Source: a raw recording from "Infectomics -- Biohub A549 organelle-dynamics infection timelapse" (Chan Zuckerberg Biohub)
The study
A collection of 3D timelapses of live A549 human lung adenocarcinoma cells carrying fluorescent organelle reporters, filmed with or without flavivirus on a combined label-free and light-sheet microscope (Mantis). For this marker the record lists six Zika fields (well A2) and six uninfected control fields (well A1).

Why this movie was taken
It is one routine field of the Zika condition (MOI 5), not chosen for what it shows. Top panel: fluorescence, green = SEC61B (endoplasmic reticulum), magenta = mCherry viral infection sensor. From general knowledge, not the record, such sensors are anchored in the endoplasmic reticulum and move into the nucleus once the viral protease cuts them. Bottom panel: label-free phase of the same field, one plane. 66 frames, 30 min apart, from 3.5 to 36 h after infection (archive's timing); virus was added before filming. 0.186 µm per pixel. The fluorescence is a projection that may not span the whole cell depth, with gamma 0.7 and fixed contrast; the brightest parts can saturate. Bleaching, drift and focus are uncorrected. Fields of one well may overlap.

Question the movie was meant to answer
Do the endoplasmic reticulum, the sensor's distribution and cell shape change over time after Zika virus is added, and if so when and in which cells?

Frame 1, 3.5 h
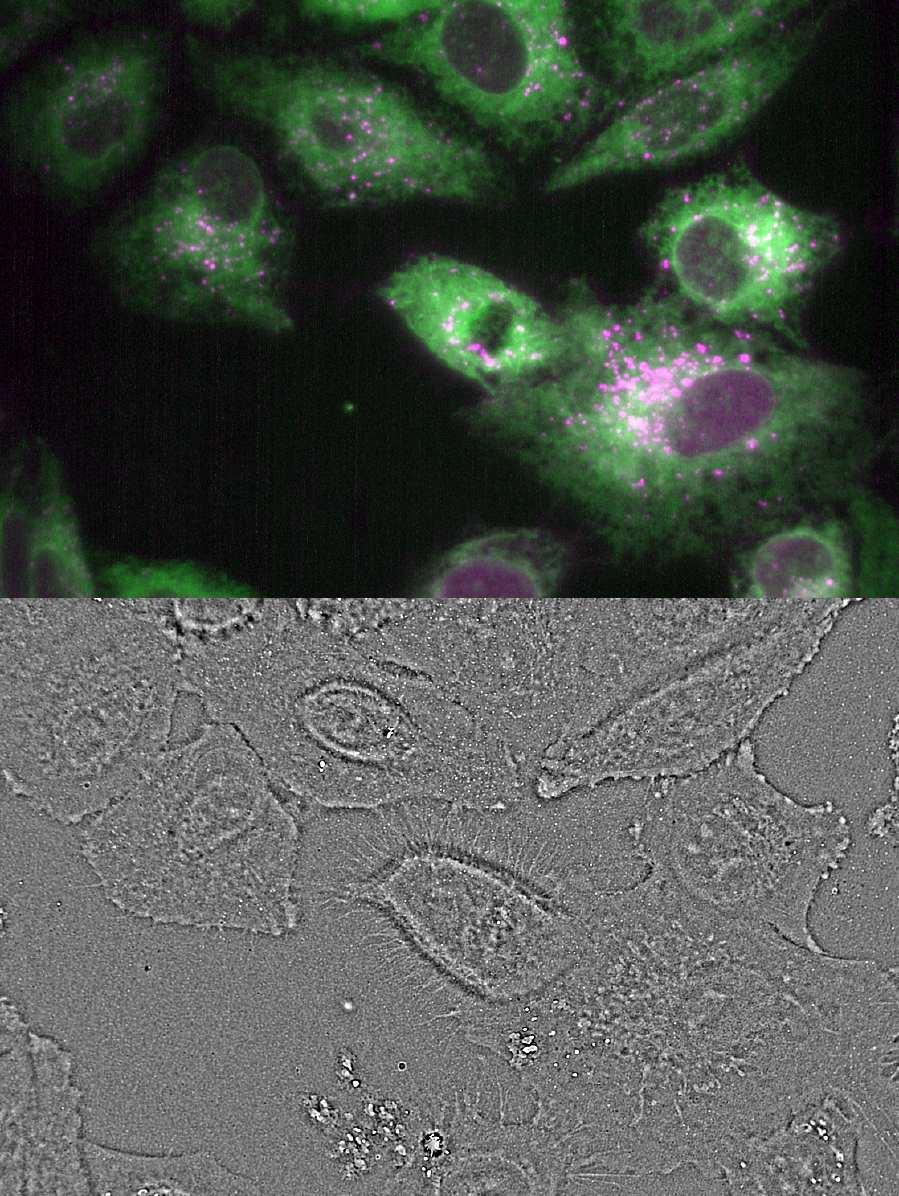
These A549 lung cancer cells are at an early stage of a Zika challenge, and most still show ordinary ER architecture. SEC61B, part of the channel that passes new proteins into the ER, marks a network running from the nuclear envelope to the thin cell edge. Zika depends on this membrane: in other work, its genome is translated there as one polyprotein, the viral protease NS2B-NS3 helps cut it, and the ER is folded into replication compartments. If the sensor works as such reporters usually do, that protease frees mCherry to enter the nucleus.

At 3.5 h the sensor sits mainly in cytoplasmic puncta, often clustered beside the nucleus, perhaps in lysosomes or as aggregates. Most nuclei are dim, but the large spread cell and a cell at the lower border already have sensor in the nucleus. This is early for substantial protease activity, so baseline leakage or high expression is more likely; only a later rise would argue for cleavage.

The compact neighbour of the spread cell has drawn in its margins, leaving radiating retraction fibres, and its ER surrounds an irregular cleared centre without a clear nuclear rim. It is probably in mitosis. The other cells remain flat and attached, so no infection-related damage is evident yet.

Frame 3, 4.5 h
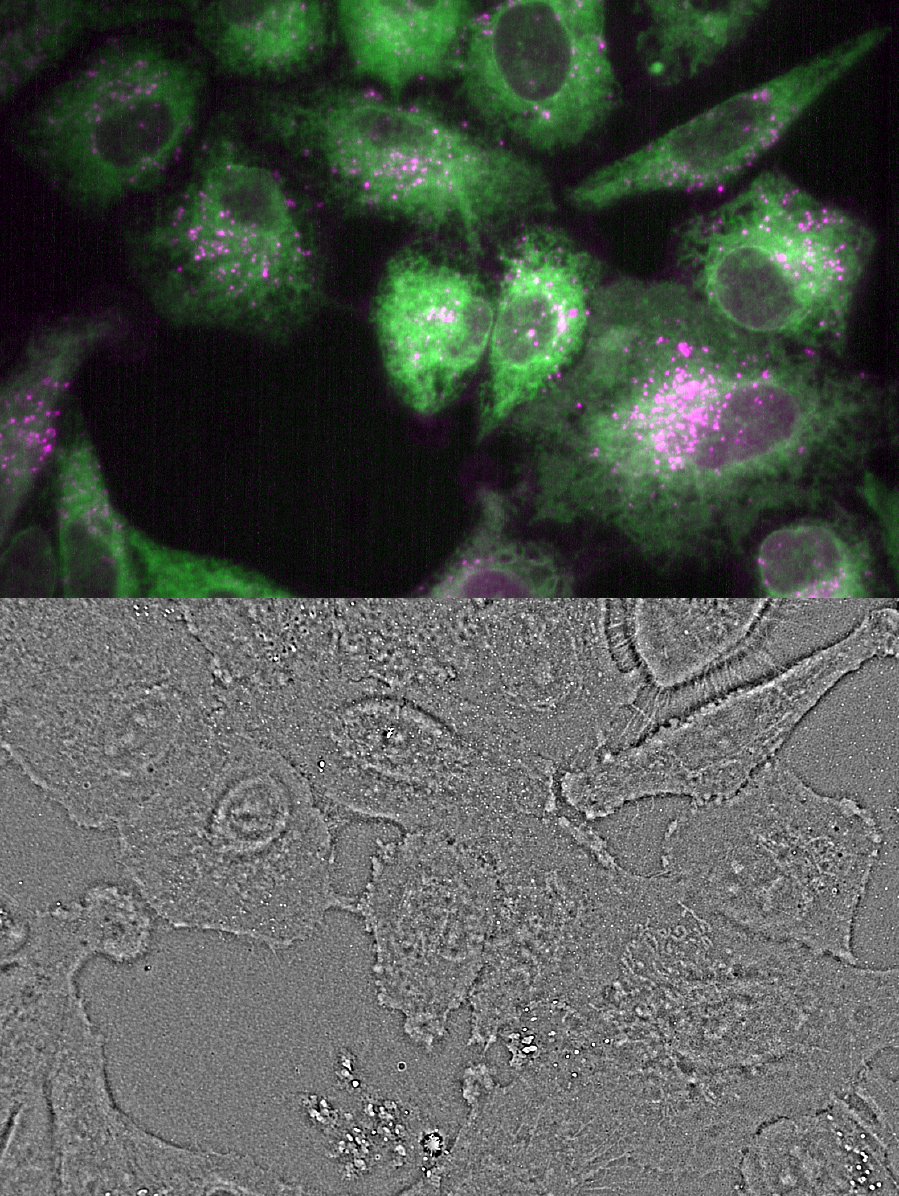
The compact cell has finished dividing, confirming the suspected mitosis. By 4.0 h two daughters lie side by side, each with SEC61B-marked ER around a re-forming nucleus; by 4.5 h they have spread and reticular ER reaches further into their margins. Both inherited sensor puncta, now gathered beside each nucleus, probably as organelles regroup around the centrosome. Their nuclei stay dim. Freed mCherry with a nuclear signal should be re-imported once the envelope closes, so these cells probably hold little cleaved sensor.

At the upper edge, another cell has pulled in its margin and left a comb of retraction fibres, perhaps entering mitosis, though detachment during migration could look similar.

The large spread cell keeps its nuclear sensor but does not gain more; the slight dimming by 4.5 h may be focus. This fits pre-existing leakage better than advancing protease activity. Cells are still dividing and moving, so infection has not visibly halted either.

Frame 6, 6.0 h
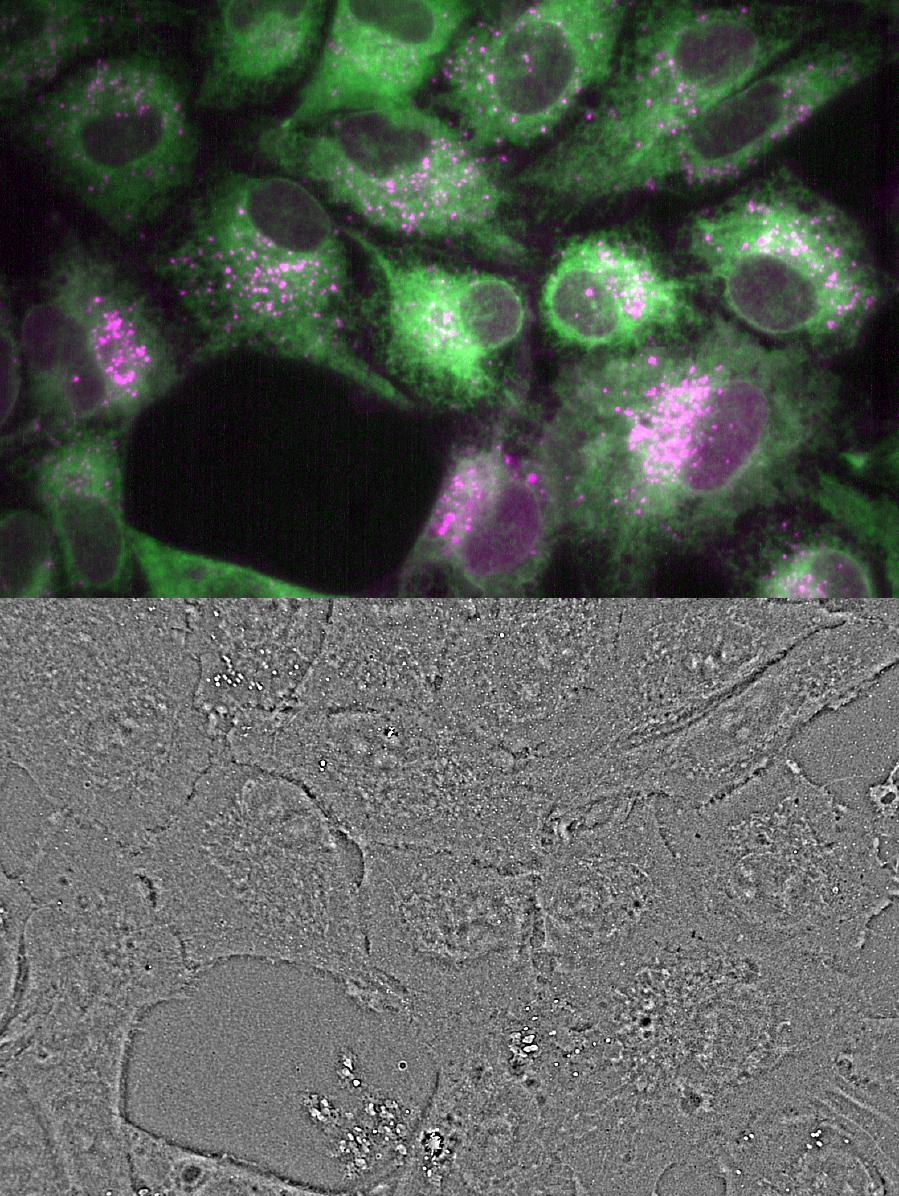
The daughter cells are settling into interphase: each nucleus is now rounder with a sharp SEC61B-marked rim, and peripheral ER has opened into a finer mesh as the pair pulls apart. One sensor punctum stays within the outline of one daughter's nucleus throughout, either overlying it or perhaps trapped as the envelope re-formed. Both nuclei otherwise remain dim.

The cell with retraction fibres at the upper edge re-spread by 5.5 h and shows a single nucleus. It had no visible nucleus while contracted and lies partly beyond the view, so a sister could be hidden; mitosis and a transient retraction both remain possible.

Neighbouring cells are crawling into the open space. The sensor-rich cell at the lower border pushed a thin protrusion between its neighbours by 5.5 h, then largely withdrew it while its body advanced. Its nucleus already held sensor at 4.5 h, so its fuller view is not new cleavage. The large spread cell's nucleus looks brighter at 6.0 h, but nuclei are sharper generally, so focus could explain that. Infection still has no clear visible effect.

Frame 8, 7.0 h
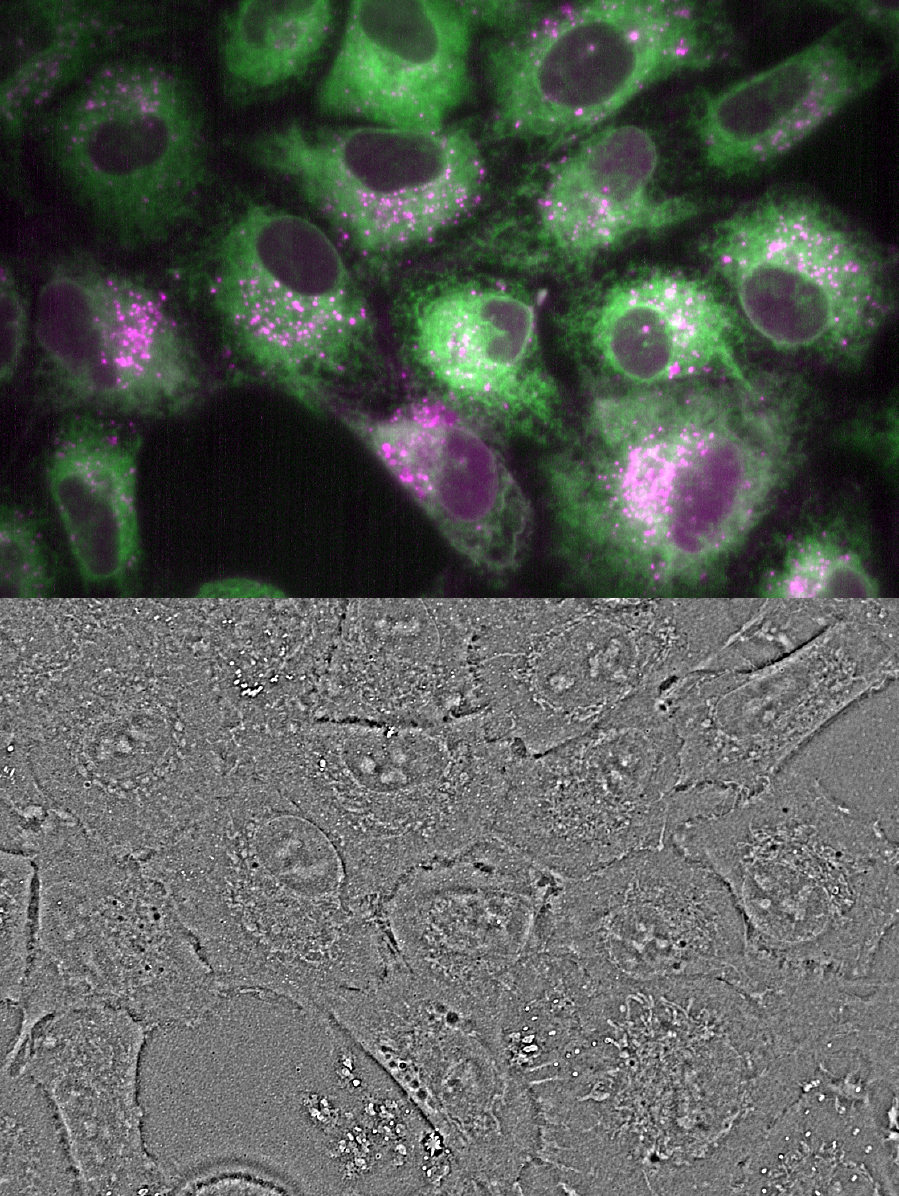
One daughter's nucleus is being indented from its ER-rich, sensor-rich side: a SEC61B-lined fold at 6.5 h becomes a deep notch by 7.0 h, leaving the nucleus kidney-shaped. Its sister's nucleus stays round. Zika can produce kidney-shaped nuclei in other work, as replication membranes accumulate beside them, but this nucleus remains dim for sensor. Uneven nuclear reassembly after mitosis, or pressure from organelles around the centrosome, is at least as likely. A small body carrying both signals now sits between the sisters, possibly a midbody remnant.

The sensor-rich cell at the lower border keeps migrating. It reaches upward along the open space, and its smooth, straight edge by 7.0 h suggests contractile tension. Its trailing ER has opened into coarse strands, probably as the cell thins. In the upper right, two closely packed cells separate.

No previously dim nucleus clearly gains sensor, and the two nuclei already holding it show no sustained rise, so protease activity remains undetected.

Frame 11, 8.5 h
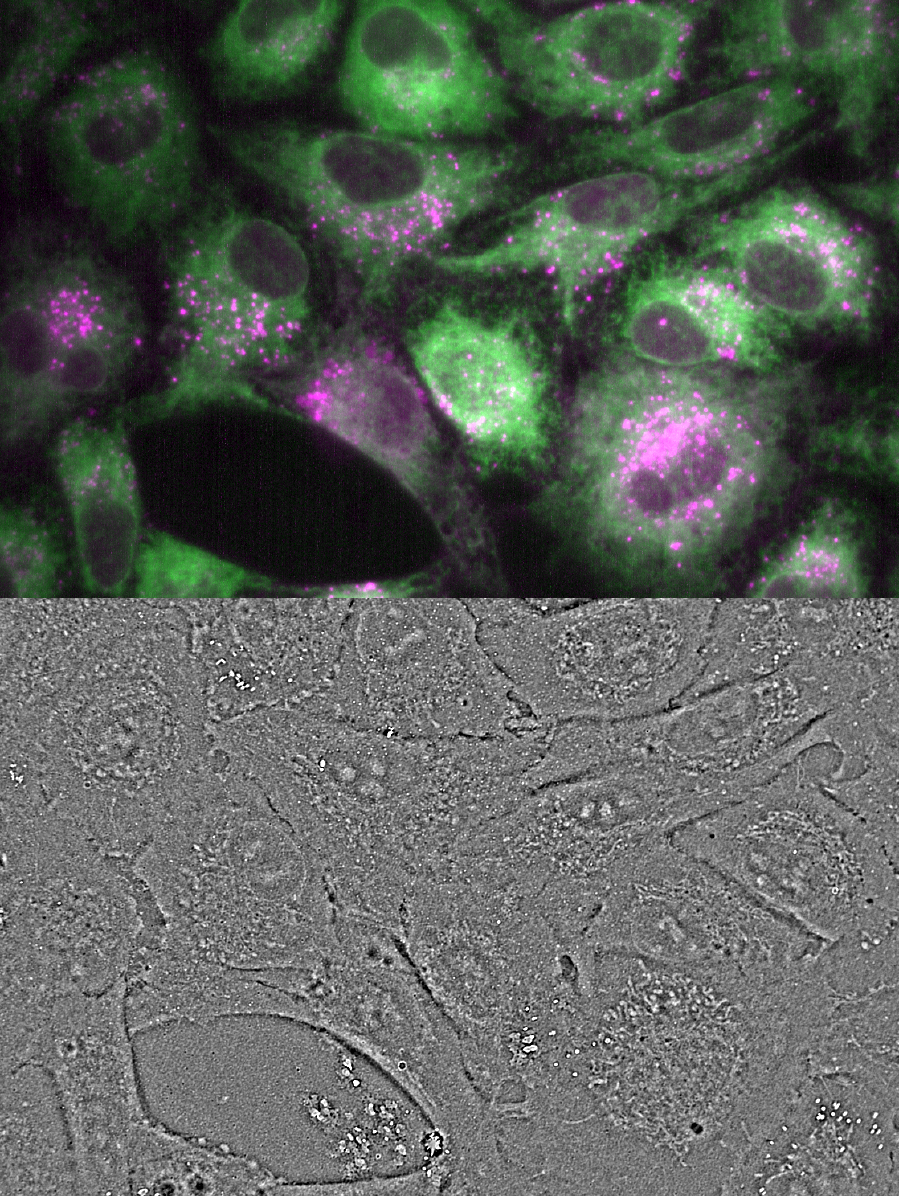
The notched daughter cell now has bright ER and sensor puncta across its nucleus rather than beside it. At 7.5 h SEC61B still traces a fold within the nuclear outline; by 8.5 h the rim is hardly visible. The cell has probably thickened, or its ER has moved over the nucleus, though focus could contribute. Because the notch can no longer be followed, it remains weak evidence for Zika remodelling.

The large spread cell rearranges its nucleus and surrounding organelles. Its nucleus turns and changes outline, ending as two apparent lobes, while puncta move from one side to lie around and over it. A band of overlying organelles could exaggerate that split. Its nuclear sensor does not rise.

The sensor-rich migrating cell draws out a thin, ER-poor tail along the open space. It and its neighbours now enclose that space with a smooth curved margin, probably under actomyosin tension. Farther up, a compact cell becomes spindle-shaped, ER filling its tapering processes. No dim nucleus clearly gains sensor.

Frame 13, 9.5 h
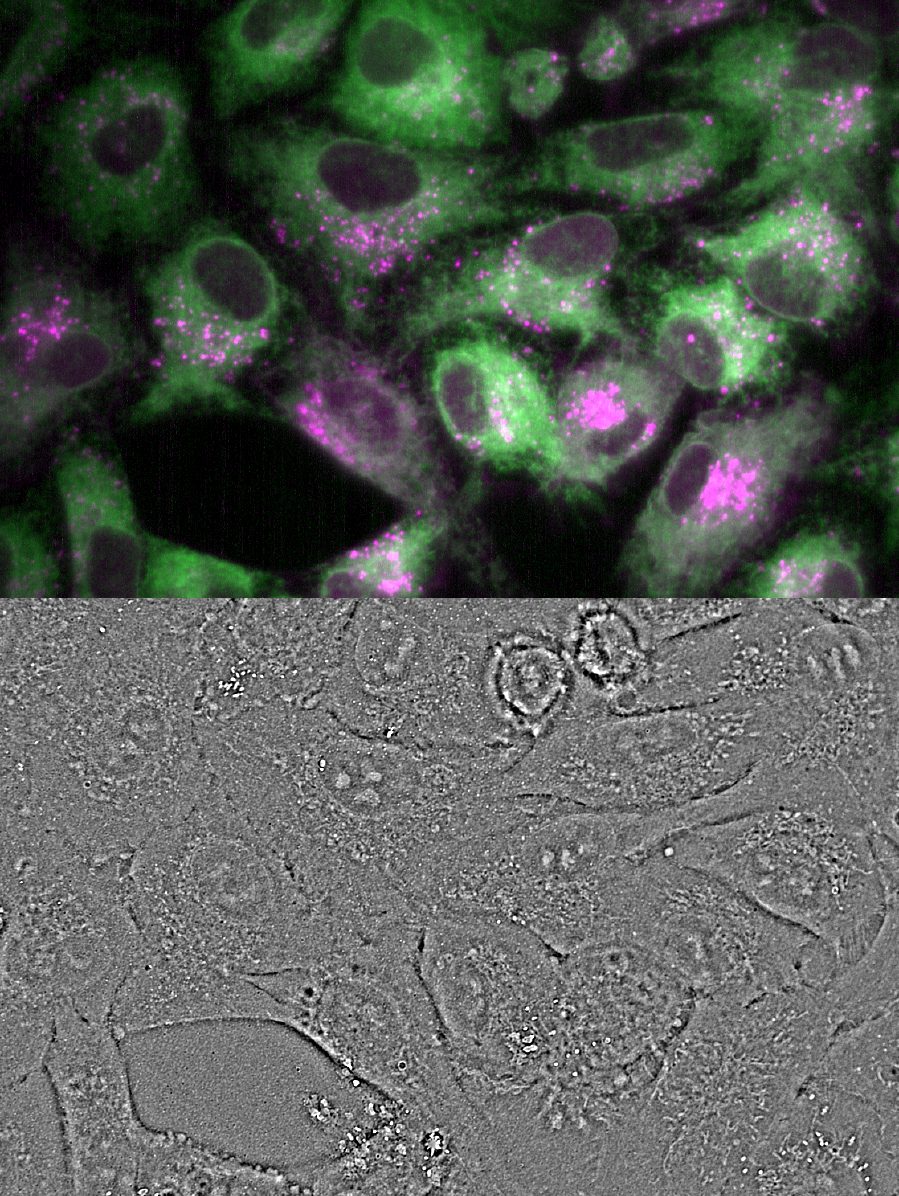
The large spread cell, one of those that already held nuclear sensor, divides. By 9.0 h its margin has sharpened and drawn in, its nuclear rim is gone, and sensor puncta gather around a central zone that excludes ER, probably chromosomes and spindle. By 9.5 h two daughters have separated, each with one dense cluster of puncta beside a re-formed nucleus. The nuclear turning and lobing seen at 8.5 h may thus have been an approach to mitosis. Nuclear sensor would have mixed with cytoplasm once the envelope opened. Neither daughter's nucleus exceeds the parent's, though re-import may be incomplete, so protease activity remains undetected.

Near the upper edge, another cell contracts by 9.0 h and is replaced by two small, rounded cells, each containing ER and puncta. Division fits best, but they have yet to re-spread.

The earlier notched daughter again shows a smooth, nearly oval nucleus with ER to one side. That reversal favours temporary deformation over stable Zika remodelling.

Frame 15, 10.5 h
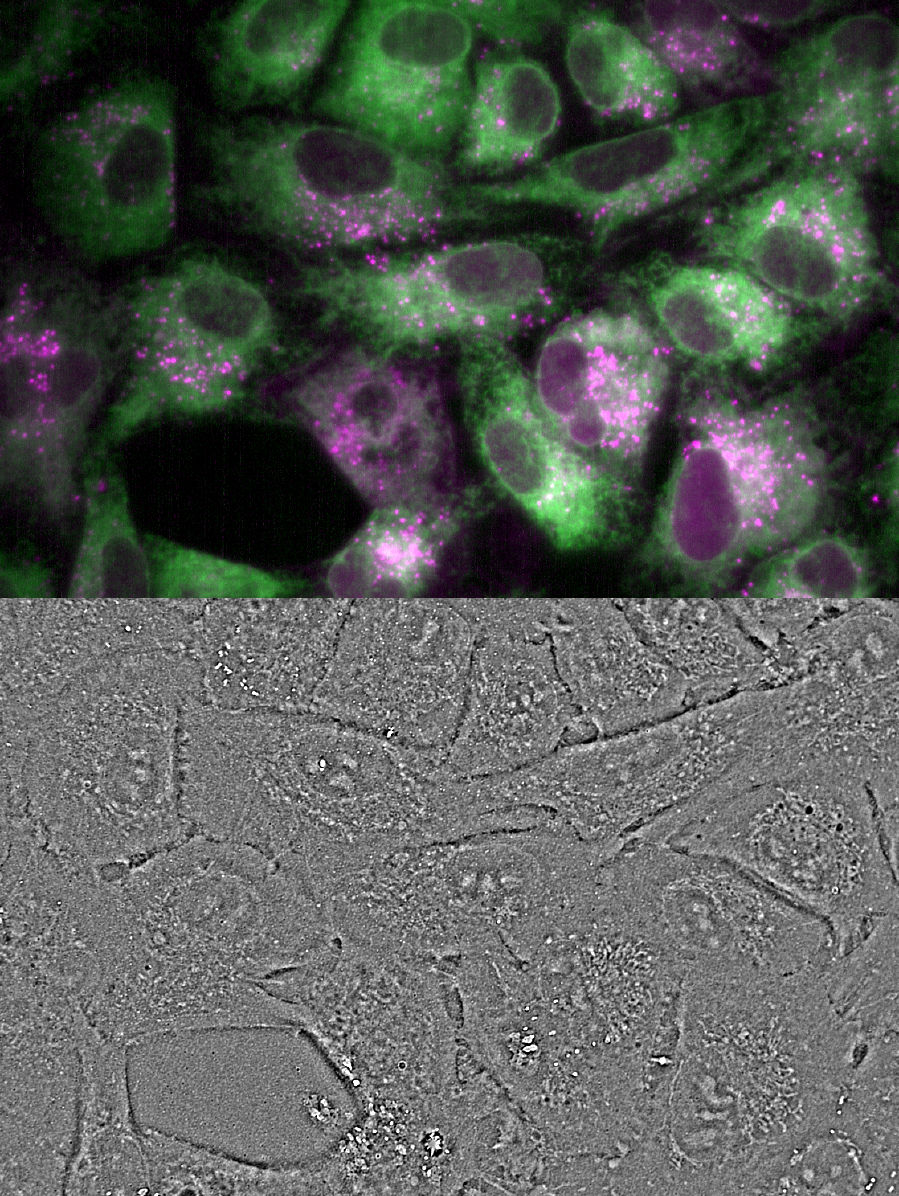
The two daughters of the large spread cell are pulling sensor back into their rebuilt nuclei. Both nuclei were dark at 9.5 h, fill with mCherry by 10.0 h and enlarge, most clearly in the lower sister, while their dense puncta disperse beside them. Such fast, paired filling right after division fits re-import of mCherry already freed in the parent, so it is poor evidence for new protease activity. By 10.5 h the other sister shows a large and a small nuclear body, either a lobed nucleus pressed by organelles or a micronucleus.

The sensor-rich cell beside the gap loses its nuclear outline by 10.5 h: sensor spreads through the cytoplasm around irregular, ER-excluding areas. It is probably in mitosis, though still flat.

The small rounded pair near the upper edge re-spreads with clear nuclear rims, confirming division. In the first daughter pair, the punctum over one nucleus is gone by 10.5 h, favouring an overlying organelle over a trapped one.

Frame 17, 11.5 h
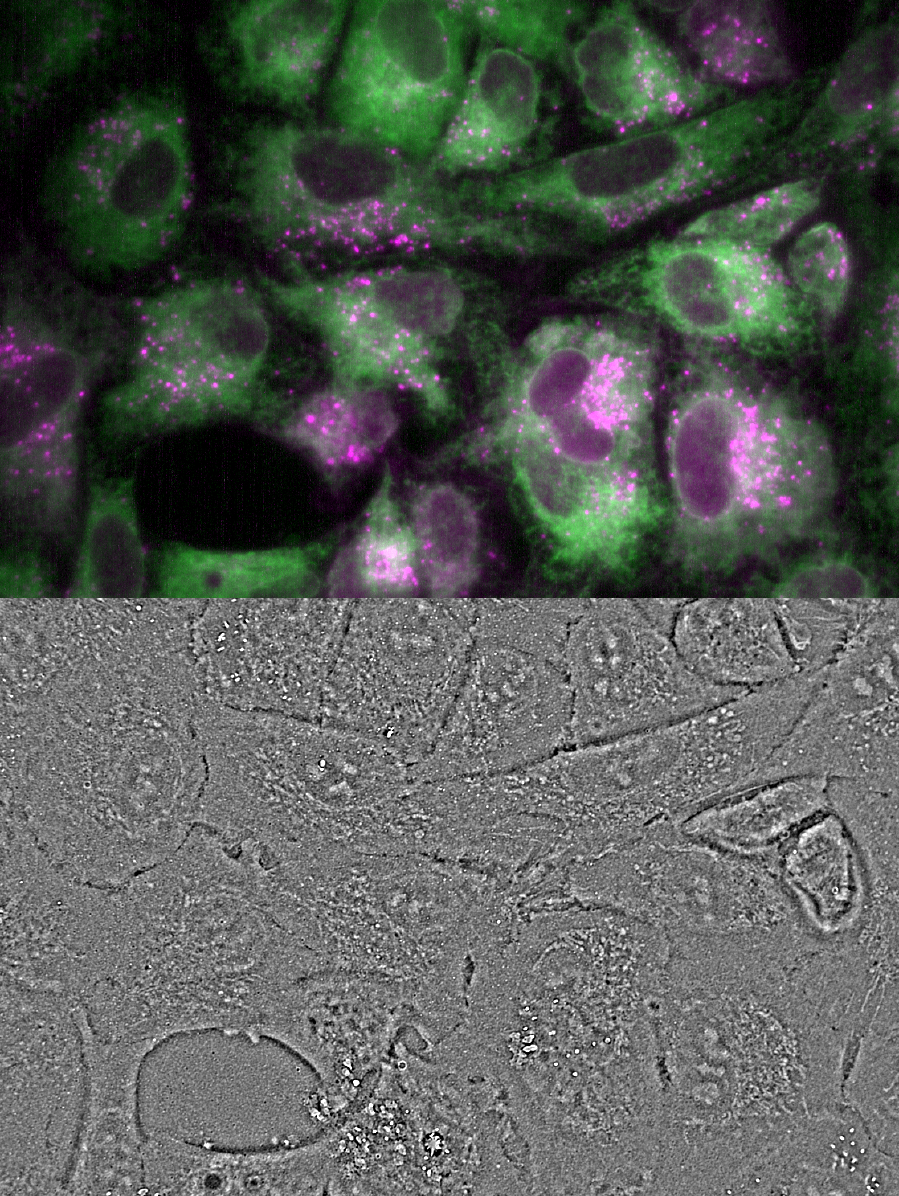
Two more cells complete division, so the cell cycle still runs at 11.5 h. The sensor-rich cell beside the gap, suspected to be in mitosis, has become two small rounded daughters by 11.0 h. They separate and flatten by 11.5 h, the lower one with a clear nuclear rim. At the right, a cell with an intact nucleus at 10.5 h rounds up by 11.0 h around a bar-shaped region free of ER, probably its metaphase plate, and is two daughters by 11.5 h.

In the large spread cell's progeny, the smaller nuclear body of one daughter swells and abuts the larger, curving around the puncta cluster. A lobed nucleus now fits better than a micronucleus. Its sister's nucleus becomes indented beside its own cluster, so organelle crowding probably shapes both. Their nuclear sensor looks steady or slightly dimmer, suggesting re-import has levelled off.

The gap's margin rounds into an oval, probably under tension after the dividing cell withdrew. No dim nucleus convincingly gains sensor.

